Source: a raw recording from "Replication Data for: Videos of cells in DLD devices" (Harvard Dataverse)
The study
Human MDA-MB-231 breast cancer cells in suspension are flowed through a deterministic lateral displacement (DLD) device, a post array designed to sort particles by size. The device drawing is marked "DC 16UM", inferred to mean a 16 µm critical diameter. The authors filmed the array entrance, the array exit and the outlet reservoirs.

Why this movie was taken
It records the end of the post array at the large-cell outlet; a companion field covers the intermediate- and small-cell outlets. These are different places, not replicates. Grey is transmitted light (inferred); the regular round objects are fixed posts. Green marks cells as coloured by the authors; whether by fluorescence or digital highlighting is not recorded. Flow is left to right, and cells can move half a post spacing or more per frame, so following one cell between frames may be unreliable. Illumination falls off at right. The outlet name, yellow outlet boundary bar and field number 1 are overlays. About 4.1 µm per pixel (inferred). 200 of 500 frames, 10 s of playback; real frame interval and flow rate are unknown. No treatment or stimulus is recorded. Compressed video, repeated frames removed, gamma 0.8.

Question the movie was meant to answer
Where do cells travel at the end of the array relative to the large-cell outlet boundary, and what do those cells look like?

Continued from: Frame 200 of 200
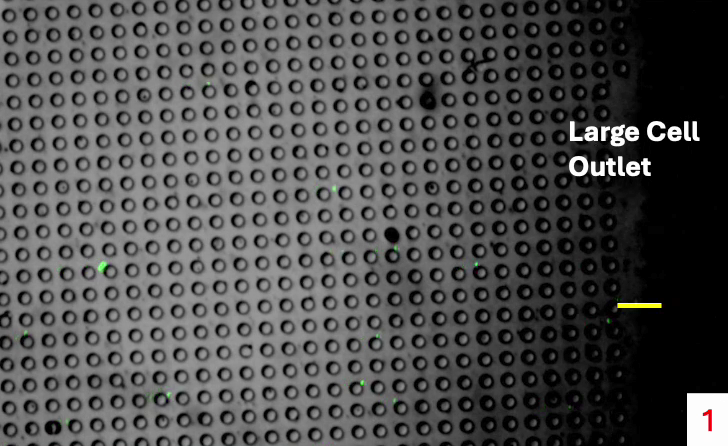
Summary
Flow carries suspended MDA-MB-231 cells through tilted post rows. In DLD generally, posts bump cells above a critical size sideways, while smaller cells weave through. Here essentially every cell that can be followed, large or small, climbs along its row toward the large-cell side; none was seen zigzagging. A very broad body exits well inside that outlet by frame 26, and cells starting lower reach the bar or leave outside it (frames 51–69). Cells sharing lanes overtake, touch and part (frames 1–4, 69–74, 149–159), so most contacts are passing encounters. Entry speeds vary about threefold. Nearly all cells then quicken, typically more than twofold, before the array end and dip just past it, yet direction stays at the row slope. A lobed body changes outline without splitting and exits inside by frame 165; another broad mark, starting far outside, misses (frame 152). By frame 200, fewer marked cells occupy the array as another broad body enters. Real times are unknown.

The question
The movie answers this partly. Cells leave on both sides of the boundary in broadly similar numbers: well inside the large-cell outlet (frames 26, 60, 165, 169), near the bar (frames 57, 134, 156), and outside it (frames 60, 152, 200). Entry lane sets the exit, and cells in one lane generally share one path out. Lane and appearance are related: most of the broadest marks occupy lanes leading inside, with a few outside, but many compact or faint cells leave inside too. The large-cell outlet is therefore enriched for broad marks rather than reserved for them. True diameters cannot be judged, because marks may cover only part of a cell and at about 4 µm per pixel a 16 µm cell spans four pixels. Bar-level fates and sorting efficiency remain unresolved. Divider walls beyond the posts, visible in the companion field, probably settle bar-level fates in darkness here.

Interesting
First, some broad bodies keep together while changing outline around posts (frames 152–165, 194–200). They could be bound clusters or unusually large, perhaps polyploid, soft cells. I am fairly confident they stay together, but not about their identity. Nuclear and membrane staining with faster, high-magnification imaging would decide.

Second, many cells touch and separate within a few frames, suggesting weak adhesion on brief contact under flow. Confidence is moderate, since cells may pass at different depths without touching; one slow pair stayed close (frame 200). Testing needs depth-resolved imaging, with varied flow, calcium or adhesion blocking.

Third, small-marked cells hold high lanes and climb like broad ones (frames 60, 194–200). The climbing is well supported, the cause uncertain. They may be larger than their marks, or the working threshold may lie below 16 µm: the visible row tilt of about 1 in 18 and gaps of roughly 30 µm, put into the usual empirical formula [PMC10043002], suggest nearer 10–13 µm. Blurred post edges make that rough. Whole-cell dye, sizing of collected outlets, and rigid beads alongside softened or stiffened cells would separate size from deformability.

